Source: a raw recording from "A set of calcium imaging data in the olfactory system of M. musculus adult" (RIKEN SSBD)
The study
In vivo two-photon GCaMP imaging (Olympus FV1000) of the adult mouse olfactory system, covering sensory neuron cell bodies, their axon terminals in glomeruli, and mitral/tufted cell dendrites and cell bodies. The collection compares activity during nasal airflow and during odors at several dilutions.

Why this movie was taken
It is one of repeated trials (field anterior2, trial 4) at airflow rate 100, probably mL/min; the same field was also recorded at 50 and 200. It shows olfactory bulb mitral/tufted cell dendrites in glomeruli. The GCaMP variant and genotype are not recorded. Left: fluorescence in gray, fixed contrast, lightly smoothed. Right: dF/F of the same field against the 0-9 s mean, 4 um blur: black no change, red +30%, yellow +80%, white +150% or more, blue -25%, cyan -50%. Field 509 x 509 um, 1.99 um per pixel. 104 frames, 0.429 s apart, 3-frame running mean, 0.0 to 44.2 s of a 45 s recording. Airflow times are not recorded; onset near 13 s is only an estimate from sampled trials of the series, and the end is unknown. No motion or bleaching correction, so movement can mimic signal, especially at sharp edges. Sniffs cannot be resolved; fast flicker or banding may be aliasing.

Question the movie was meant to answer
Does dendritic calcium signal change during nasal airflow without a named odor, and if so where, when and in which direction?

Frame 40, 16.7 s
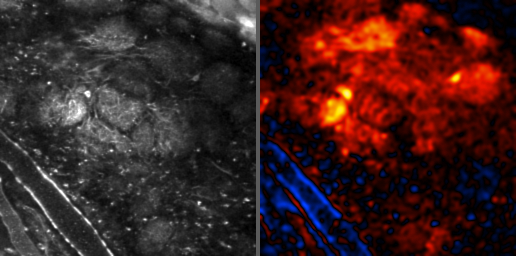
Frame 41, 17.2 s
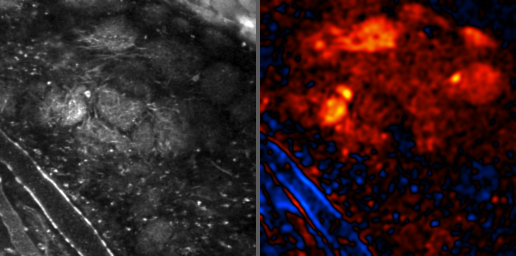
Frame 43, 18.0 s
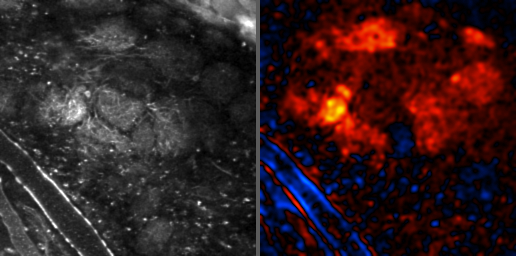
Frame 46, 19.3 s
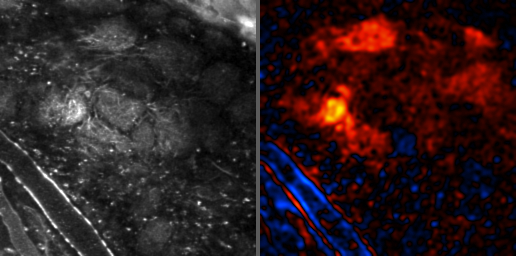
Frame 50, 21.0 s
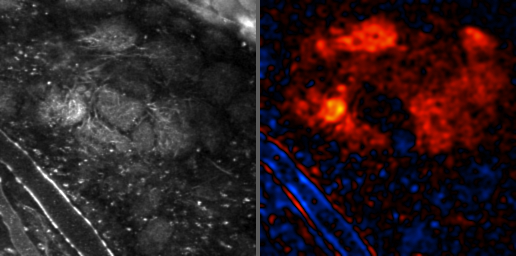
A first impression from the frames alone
One patch appears to fall below rest during the sustained response and rise after it ends: a candidate suppressed-then-rebound unit. Seen in frames: a compact patch roughly 50-60 um across is below its early mean from about 16.7 s and recurs in most frames to 22.3 s, while other glomeruli are still excited. The same place, as far as the sheets allow, is where the late weak rise of about 5-10% appears at 28.8-30.5 s and again at 35.2-37.8 s. The notes describe the late rise but not the earlier dip there. Established knowledge: periglomerular and short-axon circuits can inhibit tufts whose receptor channel is weakly driven, and release from inhibition can cause rebound. Inference: this may be a weakly labelled glomerulus inhibited during the stimulus and disinhibited afterward. It would be better evidence for suppression than the small central glomerulus, because it reverses sign at one site. The dip is small, about 5% by eye, the tissue is dim, and tissue shift during vessel dilation overlaps the dip.

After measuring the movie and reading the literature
Smell-centre patch dims during airflow, then brightens
In one spot of one mouse's olfactory bulb, in all six airflow recordings checked, the calcium signal rises briefly, falls a few percent below rest while neighbours stay active, then rises above rest for about ten seconds; what causes the fall, and whether it causes the later rise, was not tested.

What is missing comes first: no drug block, structural channel, z-stack, airflow or breathing times, or no-airflow trial. Cause is therefore untested.

What is seen: a dim, glomerulus-sized patch below and right of the main cluster rises briefly near 13 s, falls below rest while many glomeruli remain active, then stays above rest for about ten seconds. This holds in 6 of 6 trials of one field in one mouse. Each region was drawn from the other trials' late rise; dips were -3.7 to -6.2% and late rises +6.4 to +10.8%. Each exceeds every 12-frame baseline window in its trial, and none of 117 local discs outside the patch dips in all six. The first reader was right about both phases and the shared site, but omitted the onset rise.

Could processing make it? A three-frame mean cannot create a ten-second rise or reverse its sign. Display gamma and an unknown offset change the size, not the sign, in 6 of 6. Trial averages were used only for maps and to draw the region; every trial is counted alone.

The late rise is the firm part, since the large vessel is then at resting width. The dip is weaker. It overlaps vessel dilation in all six. A thin rod in the patch dims more with greater dilation, as a focus shift might cause; without it the dip shrinks to -1.2 to -5.6% and is marginal in one trial. Against a simple vascular account, deeper dips do not go with larger dilation, and in the 50 trial the patch stays low about three seconds after the vessel is half recovered. Across trials patch and vessel recovery do agree, mostly through that one trial.

Rebound remains an inference. Dip depth does not predict the rise in six trials. The central glomerulus rises late after excitation. A left-hand site rises late in 6 of 6 after only a brief fall, and a small central glomerulus falls without a sustained rise.

The nearest known paper opened is PMC3578271: odor-inhibited juxtaglomerular cells, four of seven with rebound firing. What is left as new is airflow without a named odor in a mitral/tufted-labelled patch. Another paper ties most such suppression to reduced input, and sniff bursts can imitate offset responses. The record has no paper text and none was found.

Next: a structural channel, recorded breathing, varied airflow duration, and GABA-receptor block.

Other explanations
1. Vascular light loss or small focus shift makes the dip, and a separate real activity makes the rise, about 35%. For: the overlap and rod scaling above; the small central glomerulus (-3.7 to -6.8% in 5/6) and the left site both fall at 24-26 s in 6/6 (-5.0 to -8.7 and -2.4 to -7.3%), so late dips are not unique to this patch. Against: no graded relation with dilation; 0 of 117 local discs dip in all six. But those discs keep some onset excitation (15 of them under 25%), so a shared small loss could be masked there.
2. Delayed activity unrelated to suppression, about 45% as an account of the rise alone. For: the left site (x 72, y 165) rises +7 to +16% in 6/6 after strong excitation, with mixed sign at frames 42-53 (-4.2 to +6.3%, negative in 4 of 6) and only a short fall at 24-26 s; the central glomerulus rises +2 to +20% in 6/6 after sustained excitation, not suppression. Against: the left site's short fall before its rise is also compatible with rebound.
3. Sniffing change after airflow, about 10%; known to mimic offset responses (PMC3610170). Against: most glomeruli do not rise. No breathing trace.
4. Astrocyte or another cell type, about 5%; not tested.
5. Noise, bleaching or display artefact for the whole sequence, under 3%.

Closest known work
PMC3578271 (opened), nearest: in vivo two-photon imaging in mouse; INHIBITED juxtaglomerular cells lose calcium and firing during odor, 4 of 7 recorded cells then fired above prestimulus level; 11% of responding glomerular regions INHIBITED, 2% OFF. Same: suppression then rebound, and inhibited glomerular regions. Differs: odor, dye-loaded juxtaglomerular cells, rebound shown in spikes. Left as new: the down-then-up sequence in one patch of a mitral/tufted-labelled field (labelling per the record) with airflow and no named odor, 6 of 6 trials.
PMC8059884 (opened): suppressed mitral/tufted glomeruli, usually with less glutamate input. Differs: odor; no overshoot in passages read.
PMC11908152 (opened): suppressed mitral/tufted glomeruli in awake mice. Differs: odor; no rebound in passages read.
PMC3610170 (opened): sniff bursts can produce apparent offset responses; a rival.
PMC3027679 (not opened, abstract): nasal flow rate shapes mitral/tufted odor responses in rat.

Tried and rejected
Motion as the whole cause: shifts about 0.4 px or less and the same signs unregistered (dip -3.3 to -6.0, late +6.5 to +10.4%). Puncta brightness as a focus check: -10 to +7% between trials, so uninformative and focus is not excluded. Rod dip as clean evidence: scales with vessel width, not relied on. Loss of fast fluctuations in the dip: also seen in the ring, not specific. Ring subtraction as proof: the ring is excited, so raw traces were used. Flow-rate effect: one trial each at 50 and 200, not tested. My earlier statement that the left site rises without a clear dip was too simple: it falls briefly at 24-26 s in 6/6.

